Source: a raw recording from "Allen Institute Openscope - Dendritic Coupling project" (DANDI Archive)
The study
Awake head-fixed mice, free to run on a wheel, watched a screen while a dual-beam two-photon mesoscope recorded two depths of visual cortex at once. The collection was made to test whether coupling between apical dendrites and cell bodies depends on how well visual input matches predictions.

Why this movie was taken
It is one recording of many, not chosen for its content, and may be uneventful. Male mouse 631188 (Rbp4-Cre;Camk2a-tTA;Ai93, 141 days old) expresses GCaMP6f in layer 5 pyramidal neurons of primary visual cortex; brightening reports calcium rises with activity. Left: nominal depth 25 µm, aimed at apical dendrites. Right: 300 µm, aimed at cell bodies. A bright cell can ghost at the same spot in the other panel. Blank screen 0 to 9.9 s; then regular 'rotate' Gabor sequences without violations to 44.4 s (four 0.3 s images, then 0.3 s blank, every 1.5 s). Mean running speed is 0 cm/s except 1 cm/s at about 29 to 31 s. Recorded at 10.7 Hz; three raw frames averaged per frame (about 0.28 s), so single 0.3 s images are barely resolved. Motion-corrected and denoised by the authors; fixed contrast set separately per panel; scale not recorded; orientation may be rotated or mirrored.

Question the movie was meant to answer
Does activity in each plane differ between blank screen and Gabor sequences, and how do signals in the two planes relate in time?

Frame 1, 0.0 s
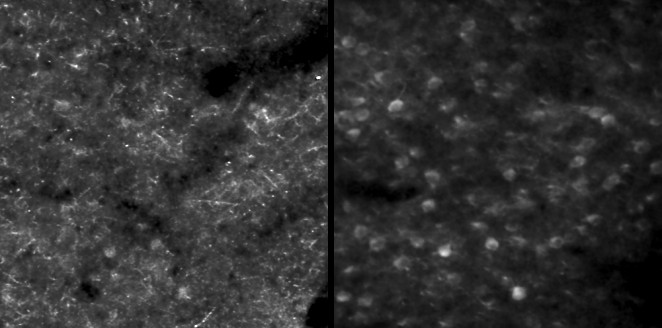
Layer 5 pyramidal neurons, the main output cells of visual cortex, are being sampled at two ends. Their cell bodies lie deep, and their apical dendrites climb to the surface and branch into tufts in layer 1. In general, feedforward input arrives largely near the soma and basal dendrites, while feedback from higher areas lands heavily on the tuft. Tuft calcium spikes can drive bursts at the soma, and back-propagating action potentials can carry somatic firing up to the tuft. The recording asks how activity in each compartment changes when a blank screen gives way to predictable Gabor sequences.

The mouse is now stationary before a blank screen, so this frame shows baseline GCaMP6f fluorescence plus any spontaneous activity. In the superficial plane, thin dendritic segments and bright puncta, possibly spines or cross-cut branches, surround unlabelled vessels. In the deep plane, many somata appear as rings because GCaMP6f is largely excluded from the nucleus. A few filled, brighter cells may be active or simply express more indicator; one frame cannot tell. The faint round bodies among the dendrites match the positions of the brightest deep somata, so they are probably ghosts, and coincident flashes there would not demonstrate coupling.

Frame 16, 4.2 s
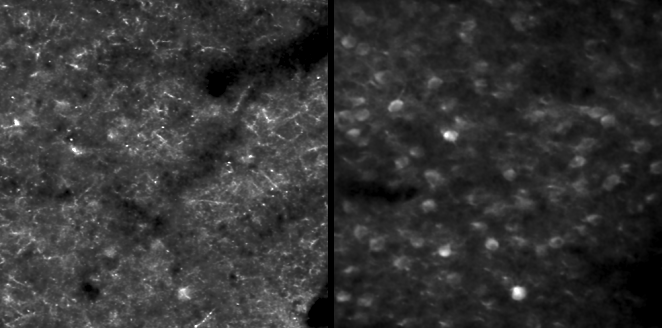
Individual layer 5 neurons fire spontaneously while the screen is blank and the mouse is still, so this activity needs neither Gabors nor running. One already bright soma steps up at 1.7 to 2.0 s and then sinks only slowly. Because GCaMP6f usually decays within about a second of a brief burst, this cell probably keeps firing at a lower rate. Two dimmer somata also flash near 1.7 to 2.0 s and recover within about a second. A third, barely visible at 3.4 s, is among the brightest by 4.2 s, probably from a burst of action potentials opening voltage-gated calcium channels. Most others hold steady, so activity is sparse.

Superficially, a small cluster of puncta brightens at 1.7 s as the sustained soma steps up, then fades by about 2.8 s. It lies far from that soma's ghost, so it probably reports dendritic calcium; one coincidence cannot assign it to the cell. Two compact dendritic sites light at 4.2 s away from any brightening soma, so local dendritic spikes or back-propagation from unsampled somata could explain them. By contrast, the round body that brightens with the sustained soma sits at its matching position and behaves like a ghost.

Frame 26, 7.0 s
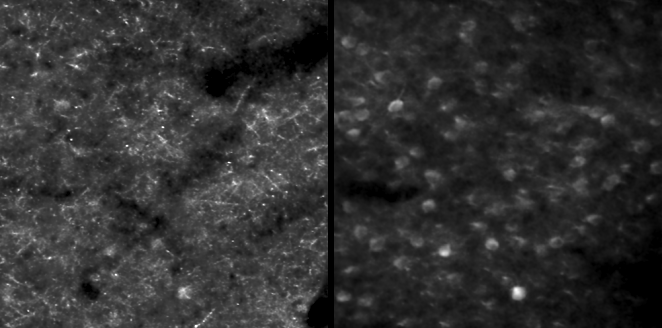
Layer 5 activity during the blank screen comes as brief, staggered bursts in individual neurons, not as a population wave. The soma that flashed at 4.2 s is dimmer by 4.7 s and near baseline by about 5.0 s, consistent with firing stopping and calcium being pumped out. A second soma flares at 4.7 s and a nearby one peaks more weakly around 5.0 s; both have largely faded by 5.6 s, leaving the plane mostly quiet. The brightest soma remains high, so it is probably still firing, although slow calcium clearance could contribute.

The two dendritic sites lit at 4.2 s have faded by 4.7 s, while that first soma is still visibly raised. Thin branches generally clear calcium faster because of their high surface-to-volume ratio, but these events may also have been smaller or begun earlier. Another dendritic patch brightens at 4.7 s, almost exactly where the second soma flashes, so a ghost could explain it without any coupling.

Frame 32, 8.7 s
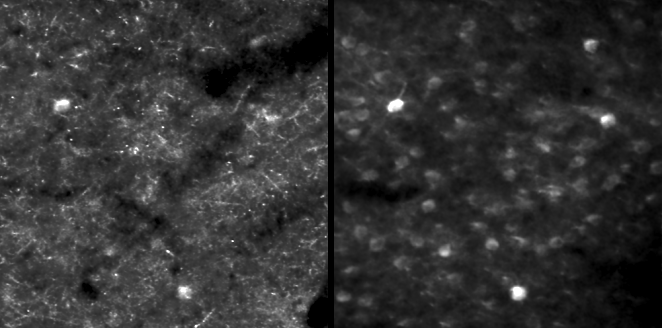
Several layer 5 neurons now fire almost together, although the screen is still blank and the mouse is still. The sustained soma, which had been sinking, climbs again from about 8.1 s. Another, barely visible at 8.1 s, begins to rise at 8.4 s; by 8.7 s it is bright and two previously visible somata have flared, one of them the cell that fired at 4.7 s. This qualifies the earlier picture of only staggered bursts: spontaneous activity can also cluster, perhaps through shared cortical input or a brief arousal shift. Most somata stay quiet, so it is not a population-wide wave. A process on one flaring soma brightens too, consistent with calcium entering a proximal dendrite during spiking.

In the superficial plane, the round flashes match the active somata in position and are best read as ghosts. The cluster of puncta that lit with the sustained soma at 1.7 s lights again at 8.1 to 8.4 s, as that soma climbs a second time. The repeat makes a shared cell possible, although nothing traces the two together. A short segment lit at 8.7 s has no bright soma at its position, so it probably reports dendritic calcium of unknown parentage.

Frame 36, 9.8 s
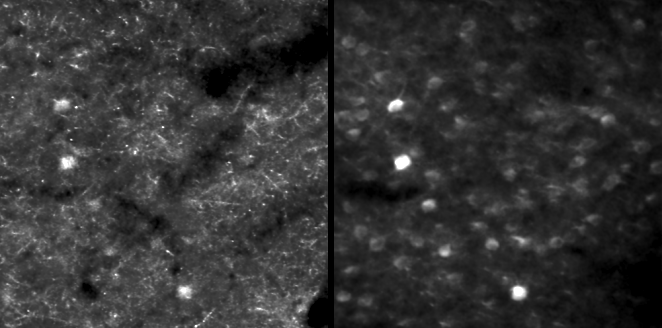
Layer 5 neurons keep handing activity from one small group to another, so the 8.7 s cluster opened a run of bursts lasting over a second. Two of its somata fade mostly by 9.2 s, but the one with the visible process stays bright to 9.2 s before declining, probably because it fired longer. At 8.9 s a soma beside the deep vessel and an elongated structure, perhaps an obliquely cut cell and its proximal dendrite, flare together and then decay. Another soma starts rising by 9.5 s and is intensely bright at 9.8 s. Because its rise begins before the Gabors start at 9.9 s, it is spontaneous, and its slow decay could contaminate the first stimulus response.

Superficially, round flashes again match active somata and look like ghosts. The short segment lit at 8.7 s peaks near 8.9 to 9.2 s, then fades, and a patch beside the corner vessel lights briefly at 9.5 s. Neither overlies a flaring soma, so both probably report dendritic calcium, but their parent cells are unknown.

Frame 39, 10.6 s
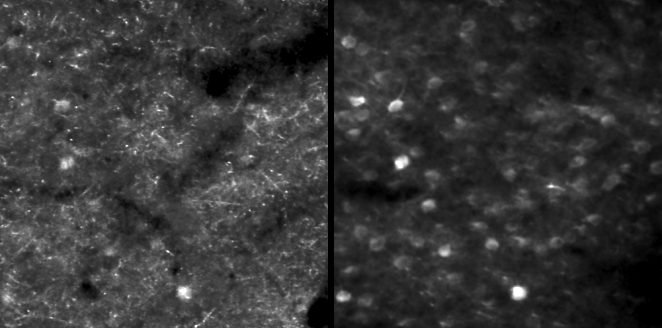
The first Gabors (from 9.9 s) are followed by a slight, diffuse brightening of both planes that peaks around 10.6 s, while only a few cells fire individually. Such a rise probably reports summed calcium in the felt of unresolved dendrites and out-of-focus somata. It fits a modest visual response, since another stationary mouse in this project brightened similarly at its first Gabors, but a rise of similar size occurred here around 4 s on the blank screen, and the planes may share light.

By 10.1 s a short branch beside the small superficial vessel and a longer process farther toward the edge light up. The branch is fading by 10.3 s, the longer process by 10.6 s. Their elongated shapes match no flaring soma, so they probably report dendritic calcium.

In the deep plane, one soma near the edge flares at 10.3 s and dims by 10.6 s, when another soma and a thin, in-plane process, probably a dendrite, brighten. The edge soma's superficial counterpart looks like a ghost. Meanwhile, the soma that fired before onset is fading, as expected from calcium clearance, while the sustained cell stays bright. Dendrites light before these somata, but similar events occurred during the blank, so this order does not establish coupling.

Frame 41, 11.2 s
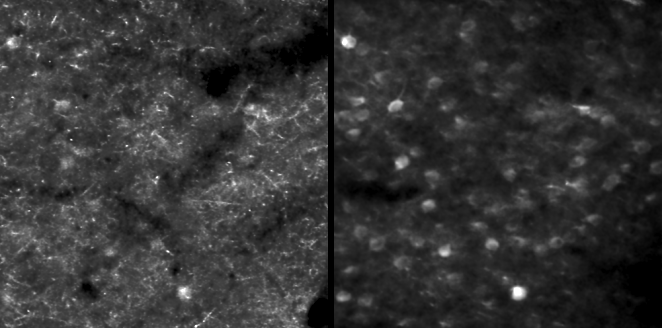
Activity in layer 5 keeps passing between a few neurons as the first Gabor sequence ends and its 0.3 s blank begins (about 11.1 s). A corner soma that was dim at 10.6 s is intensely bright by 10.9 s, probably from a burst, and remains high at 11.2 s. By then an elongated structure, perhaps an obliquely cut cell with its proximal dendrite, has also brightened. Sequence position could select these cells, but calcium lag and a single presentation leave spontaneous firing equally possible.

Other neurons recover: the two bright at 10.6 s near the same edge dim, the thin dendrite-like process loses most of its signal by 10.9 s, and the soma active before onset keeps declining.

Superficially, the spots matching the corner soma and the elongated structure brighten with them, while the one matching the declining soma fades. This tracking supports the ghost reading, although the elongated structure's counterpart lies among real dendrites. Little else changes there, so this interval offers no clear evidence of coupling.

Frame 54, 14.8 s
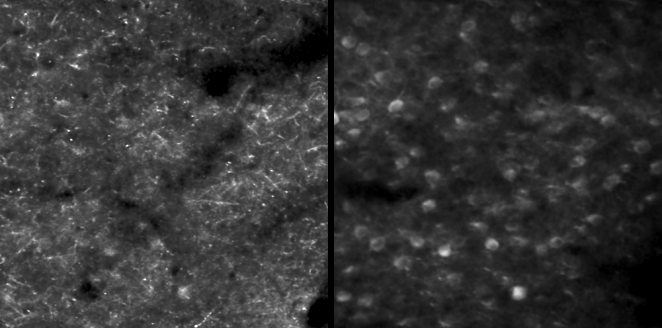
Layer 5 activity passes between single neurons through the second and third Gabor sequences, then quiets early in the fourth, with no repeating response to these sequences. The corner soma is mostly recovered by 11.7 s and does not flare again near 12.3 or 13.9 s, its earlier place in the sequence. Two skipped sequences argue against a reliable response but cannot exclude an unreliable one.

The elongated structure peaks around 11.5 to 11.7 s and fades by 13.7 s, probably after a longer burst. A small body with a short process flares at 12.8 s and another soma at 13.7 s. The sustained cell dims from its 11.2 s level but stays raised, suggesting slower firing.

Superficial spots matching the elongated structure and sustained cell follow them, as ghosts should. One compact spot flashes at 12.8 s in the same frames as the small body with its process, and both were faintly raised together around 11.2 s. The spot lies well to one side of that body's matching position, so it is not its ghost and probably reports dendritic calcium. Shared parentage is possible, but chance coincidence remains open.

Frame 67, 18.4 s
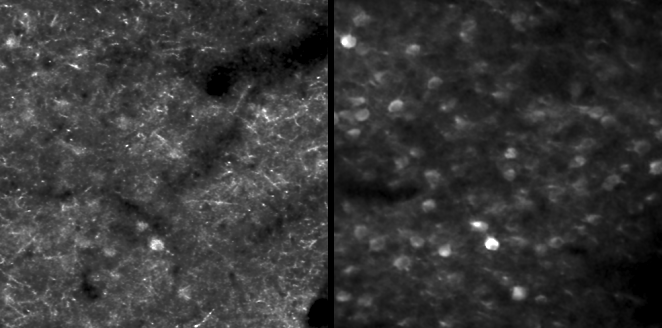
Layer 5 neurons still burst in small, changing groups, but two cells now each repeat at about the same point in the Gabor sequence. A tapered deep soma flares at 15.4 s, is back near baseline by about 16 s, and flares again at 18.4 s; both flares come about 1.0 s after sequence onset, during the fourth image. The corner soma that flared at 10.9 s, also about 1.0 s into its sequence, fires again at 18.4 s. Both stay dim at that phase in the other sequences, so unreliable selectivity for the fourth image, or for position in the sequence, would fit, as would chance.

Their partners differ: an edge soma and one beside the deep vessel join at 15.4 s, and a soma adjacent to the tapered cell at 18.4 s. The edge cell's neighbour is already rising at 15.6 s and peaks at 15.9 s, so its burst begins before that sequence's first image and cannot be a response to it.

Superficial round spots match the edge soma, its neighbour and the 18.4 s cells, so they are probably ghosts. A short, thick segment lit at 16.2 to 16.5 s has no matching bright soma, so it probably reports dendritic calcium, with its parent cell unknown.

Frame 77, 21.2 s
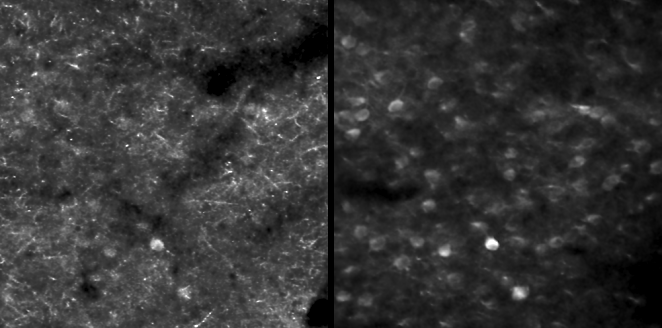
One layer 5 neuron now keeps firing through more than one Gabor sequence, while its neighbours burst briefly. The soma beside the tapered cell dims at 19.0 s, rebounds by 19.3 s and stays intense to about 20.4 s before slowly declining. Renewed spiking best explains the rebound, because calcium clearance alone could not raise the signal. Another soma flares at 19.0 s and fades within about a second, and an edge soma does so at 19.8 s. The tapered cell does not flare again, but these times barely sample the late fourth image.

Superficially, a dendritic cluster lights at 20.4 s, almost at sequence onset, and a long, thin branch follows at 20.7 s, along with sites near the corner vessel. The cluster and branch match no flaring soma, so they probably report tuft calcium; the onset at 18.9 s brought no similar event. A thin deep process, probably a dendrite, lights at 20.4 to 20.7 s, but nothing links it to the superficial events.

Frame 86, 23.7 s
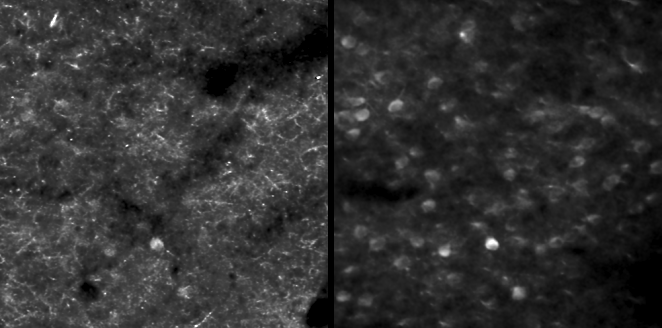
One superficial dendrite now shows an unusually clear, branch-wide calcium event. A zigzag branch below the large vessel is already lit at 21.5 s, late in the fourth image, is brightest at 21.8 s together with a second segment nearer the edge, and has largely faded by 22.3 s. A dendritic spike or back-propagating action potentials could open calcium channels across that length, and simultaneous lighting suggests, without proving, a shared tuft.

Deep down, the elongated structure and a small edge soma peak at 21.5 s. A second edge soma, the one that peaked at 15.9 s, is only beginning to rise at 21.5 s and flares at 21.8 s, decaying more slowly. The branch therefore brightens strongly about one frame before that soma, an order that would suit a dendritic spike if they shared a cell. Faster kinetics in thin branches could give the same lead, and nothing traces the branch to any of the three.

The soma beside the tapered cell fires again at 22.3 s, then eases. The corner soma flares at 22.9 s, for the third time about 1.0 s into a sequence, which strengthens the case for an unreliable sequence-locked response. Around the 23.4 s onset, the thick segment lit at 16.5 s and the thin deep process lit at 20.4 s both light again.

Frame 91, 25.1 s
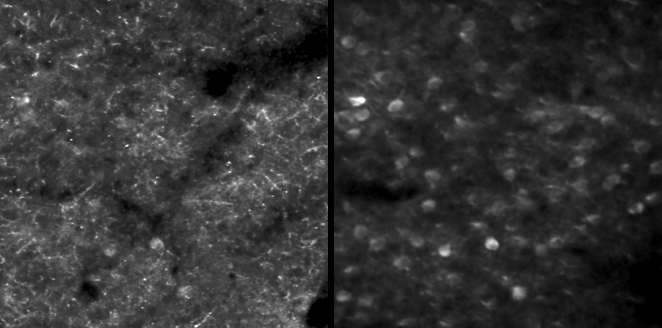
One deep layer 5 neuron gives a strong, brief burst late in the Gabor sequence while most others stay quiet. The soma near the edge, which fired at 10.6 and 19.8 s, is dim at 24.0 s, brightens by 24.3 s, peaks around 24.6 s and is falling by 25.1 s. This steep rise and slower fall suggest several action potentials followed by calcium clearance. Its three bursts peak about 0.7, 0.9 and 1.2 s into their sequences, too scattered to assign to one image. The soma beside the tapered cell dims gradually, so its firing has probably slowed.

Superficially, the patch at the bursting soma's matching position follows it, as a ghost should. Two other compact sites light together at 24.6 s and are gone by 25.1 s. Neither overlies an active soma, so they probably report local dendritic calcium. They appear after the soma begins to rise, which would allow back-propagation, but nothing traces them to that cell.

The segment and thin deep process lit near 23.5 s fade by about 24.0 s. No comparable superficial event follows the 24.9 s onset, so onset locking remains unsupported. A small deep pair near the opposite edge is brighter by 25.1 s.

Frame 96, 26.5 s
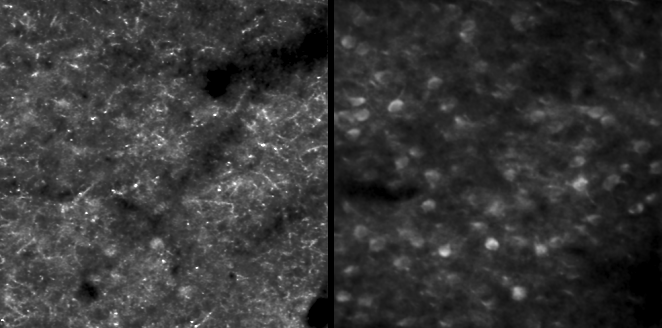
A deep layer 5 structure becomes active in two steps, and its first step again lights together with a superficial spot. The short, thick process and adjoining body that flared at 12.8 s brighten at 25.4 s and peak at 25.7 s. The compact superficial spot that lit with them at 12.8 s rises and peaks in the same frames. It lies well off the body's matching position, so it is not a ghost; the repeat makes this a candidate pairing of one neuron's soma and tuft, without showing which led.

By 26.3 s the process fades and a rounder body lights with a thin process on its other side, while that superficial spot is nearly back to baseline. At 12.8 s the process fired without this second stage, so two overlapping neurons firing in turn now seem likelier than local dendritic calcium followed by a somatic burst.

Elsewhere, the small deep pair peaks at 25.4 s and declines, and another soma lights by 26.3 s, during the blank. The late-firing edge soma clears its calcium, and its superficial ghost fades too. A short superficial segment lights at 26.5 s; it matches no active soma, so it probably reports tuft calcium of unknown parentage.

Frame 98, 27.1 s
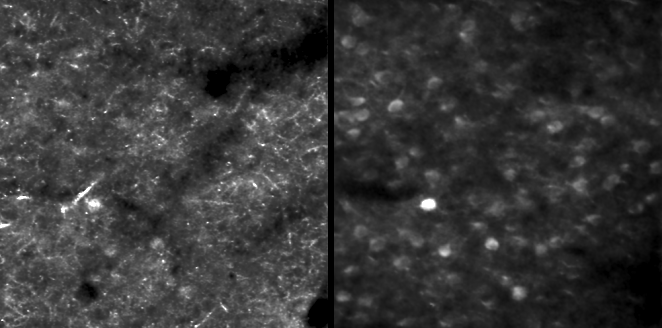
One layer 5 neuron fires hard and dendrites near it laterally light up with it, giving a strong candidate for soma-tuft coupling. The soma beside the deep vessel is dim at 26.5 s, clearly brighter at 26.8 s and intensely bright by 27.1 s. Superficially, the round spot at its matching position is best read as a ghost, but a straight branch beside that spot and two segments near the edge are not soma-shaped, so they probably report dendritic calcium.

The dendrites are nearly at their peak by 26.8 s, when the soma is less than halfway up. A tuft spike driving the burst would fit, but so would back-propagating action potentials with faster calcium kinetics in thin branches.

The same soma also fired at about 9 s, strongly, and at 15.4 s, when these branches rose only faintly or not at all. If they are one cell, its firing reaches the tuft only sometimes. In other recordings from this layer, about 40% of somatic events faded before the tuft, probably reflecting slower spike trains (PMC6974354). The alternative is two cells active together by chance.

The process-bearing cell and the soma that lit at 26.3 s fade, while another deep soma brightens at 27.1 s.

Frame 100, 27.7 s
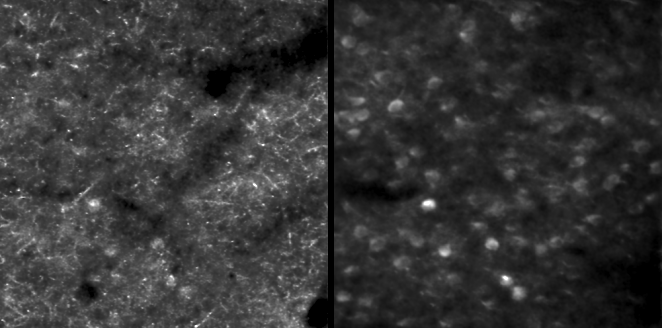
The candidate dendrite–soma event now ends in the order expected of one neuron's compartments, with the dendrites first and the soma later. The straight branch and both edge segments dim together at 27.4 s. By 27.7 s the branch is only a faint line and the segments are near baseline, while the soma beside the deep vessel is dimmer but still bright. Their joint rise and fall strengthens the case for one shared tuft. The soma's lag probably reflects slower calcium clearance in its larger volume, longer firing or both, so the earlier dendritic lead remains weak evidence that the tuft drove the burst. The round ghost tracks the soma, outlasting the branch beside it.

A separate short dendritic segment near the opposite edge flashes at 27.4 s and is gone by 27.7 s, with no matching bright soma.

Deep down, the soma raised at 27.1 s fades, and another flares at 27.7 s with a matching superficial ghost. This falls in the inter-sequence blank, so a delayed response to the fourth image or spontaneous firing could explain it.

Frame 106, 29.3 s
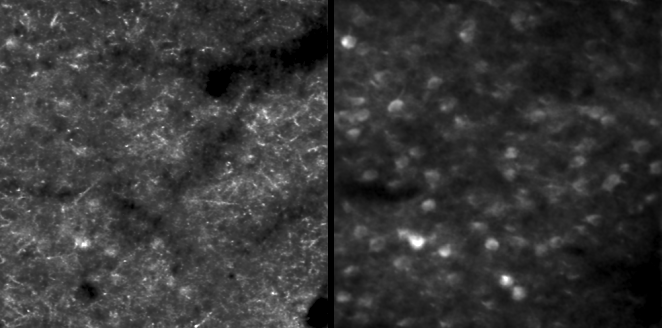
Two layer 5 cells now fire at their own repeated points in the Gabor sequence. A small deep soma that peaked at about 27.9 s dims after 28.2 s and flares again at 29.3 s, both around the end of the fourth image and the following blank. The corner soma flares at 28.8 to 29.0 s, its fourth burst about 1.0 s into a sequence after those at 10.9, 18.4 and 22.9 s. A weak preference for the fourth image or its position would fit both, but most sequences pass without a flare, and the later events coincide with the mouse's slight movement.

The soma that fired at 13.7 and 19.0 s brightens along an adjoining process at 29.0 s, then intensely in its rounder body by 29.3 s; overlapping cells remain possible. Its superficial spot is probably a ghost.

Superficially, the thick segment that lit at 16.5 and 23.5 s lights again at 28.2 s and stays bright for most of a second, suggesting a prolonged dendritic calcium event. No soma matches it consistently across the three. Part of the zigzag branch also lights at 28.8 to 29.0 s, more weakly than at 21.8 s. The edge soma that flared with it then stays quiet, so that soma is not required for this branch to light.

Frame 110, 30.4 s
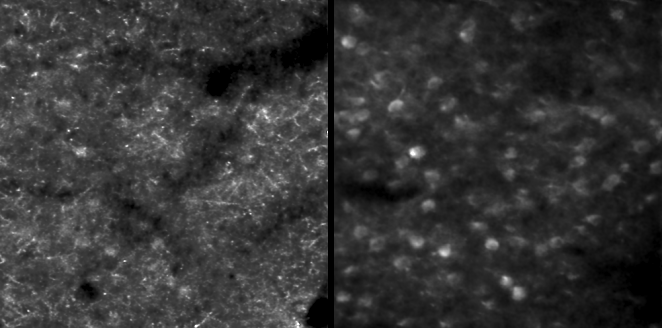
Layer 5 stays sparse through the mouse's slight movement: one burst ends and another begins, with no broad rise across neurons. In other work, locomotion increases calcium signals in both somata and tufts of visual cortical layer 5 neurons (PMC6974354), but this movement may be too small for that. The two-part structure loses its process signal by 29.6 to 29.9 s, while its body stays intense to 29.6 s before falling to less than a third of its peak rise by 30.4 s. The thinner process probably clears calcium faster, though two overlapping cells remain possible. The soma that fired at 29.3 s also dims, as does the corner soma.

Above the deep vessel, another soma begins rising at 30.2 s and is intense by 30.4 s, probably bursting around the fourth image. The superficial patch at its matching position is flat at 29.9 s and rises with it from 30.2 s, as a ghost should, so it gives no sign of an earlier dendritic signal. Brief bright sites at the very margin of the superficial plane around 29.9 to 30.2 s coincide with slight tissue motion and are weak evidence for dendritic activity.

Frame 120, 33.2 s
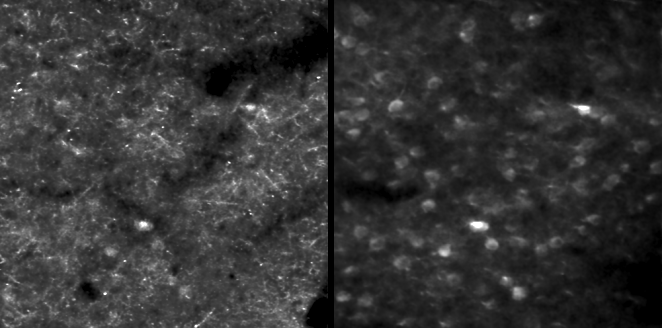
Several layer 5 cells now repeat near their earlier points in the Gabor sequence. The small soma that fired at 27.9 and 29.3 s flares a third time at 30.7 s, so it has fired around the end of three consecutive sequences. An elongated structure, probably an obliquely cut soma with its proximal dendrite, flares at 31.8 s, dims by 32.4 s and flares harder at 33.2 s, both around the third to fourth image. The tapered soma, dim at 32.7 s, is intense at 33.2 s, its third burst 0.8 to 1.0 s into a sequence. Unreliable selectivity is possible, but each cell also skips many sequences.

Several tuft sites near the superficial plane's margin light at 31.3 s together with a deep soma lateral to them. One site is already rising at 31.0 s, about a frame before the soma clearly brightens. The dendrites are mostly dark by 31.8 s while the soma stays bright, resembling the 27 s event and making this another coupling candidate, still with no visible trunk. The soma's matching superficial spot may be a ghost.

Another soma nearby flares by 32.4 s, when thin dendritic segments also light. At 33.2 s the superficial spots matching the tapered and elongated cells are probably ghosts.

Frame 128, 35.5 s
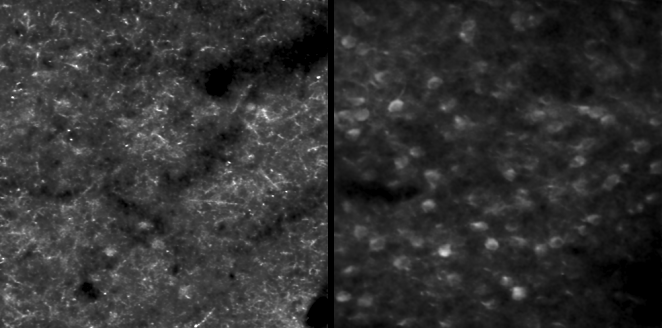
Layer 5 recovers after one more brief handover: the small soma bursts again, then calcium falls in all three active cells, leaving the deep plane quiet. That soma, which fired around the end of the sequences at 27.9, 29.3 and 30.7 s, is modest at 33.2 s and intense at 33.5 s, during the fourth image. It is dimming by 34.1 s and close to baseline by about 35.5 s. The tapered soma, intense from 33.2 to 33.5 s, declines over a similar time. Both lose calcium gradually over one to two seconds, as expected once a strong burst stops, so nothing here requires different calcium loads or late spikes.

The elongated structure is still clearly raised at 34.1 s and low by 35.2 s, falling steadily. A third flare around the third to fourth image would have interrupted that fall, so its case for image selectivity weakens, although unreliable tuning remains possible.

Superficial spots matching the two bursting somata fade with them, as ghosts should. No extended tuft branch clearly lights, so these bursts show no detectable dendritic partner. The 33.9 s onset again brings no broad response.

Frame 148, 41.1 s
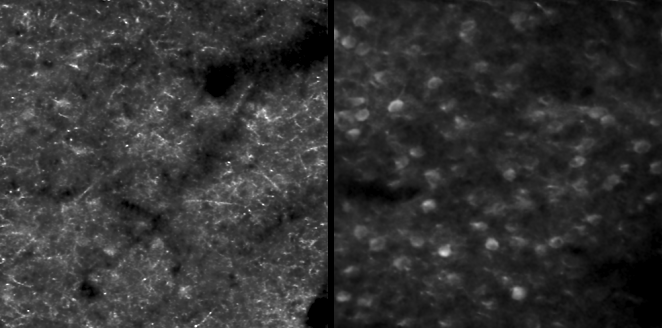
One layer 5 soma and a set of superficial dendrites light together again, strengthening a candidate soma-tuft pairing. The soma beside the deep vessel is at baseline at 39.9 s and bright by 40.2 to 40.5 s. The straight branch and the segments toward the nearby edge that lit at 27 s rise in the same frames. By 41.1 s the segments and branch are near baseline and the soma has mostly faded. This burst is only about half as bright as the soma's 9 s event, which barely lit these branches, so somatic calcium alone does not predict whether the tuft joins. That points to a condition set in the tuft or by spike rate, or to two cells that sometimes coincide. With everything rising within one frame, tuft spike and back-propagation remain equally possible. Both paired events fall early in a Gabor sequence, but most sequences lack one.

Elsewhere, the edge soma that peaked at 15.9 and 21.8 s bursts at 36.9 to 37.4 s, with a superficial ghost. The tapered soma fires at about 38.0 s, its fourth burst around the third to fourth image, and the corner soma flares weakly at 39.4 s, its fifth at about 1.0 s. Superficial flashes at 36.6, 38.3 and 38.8 to 39.1 s match no bright soma, so they probably report dendritic calcium.

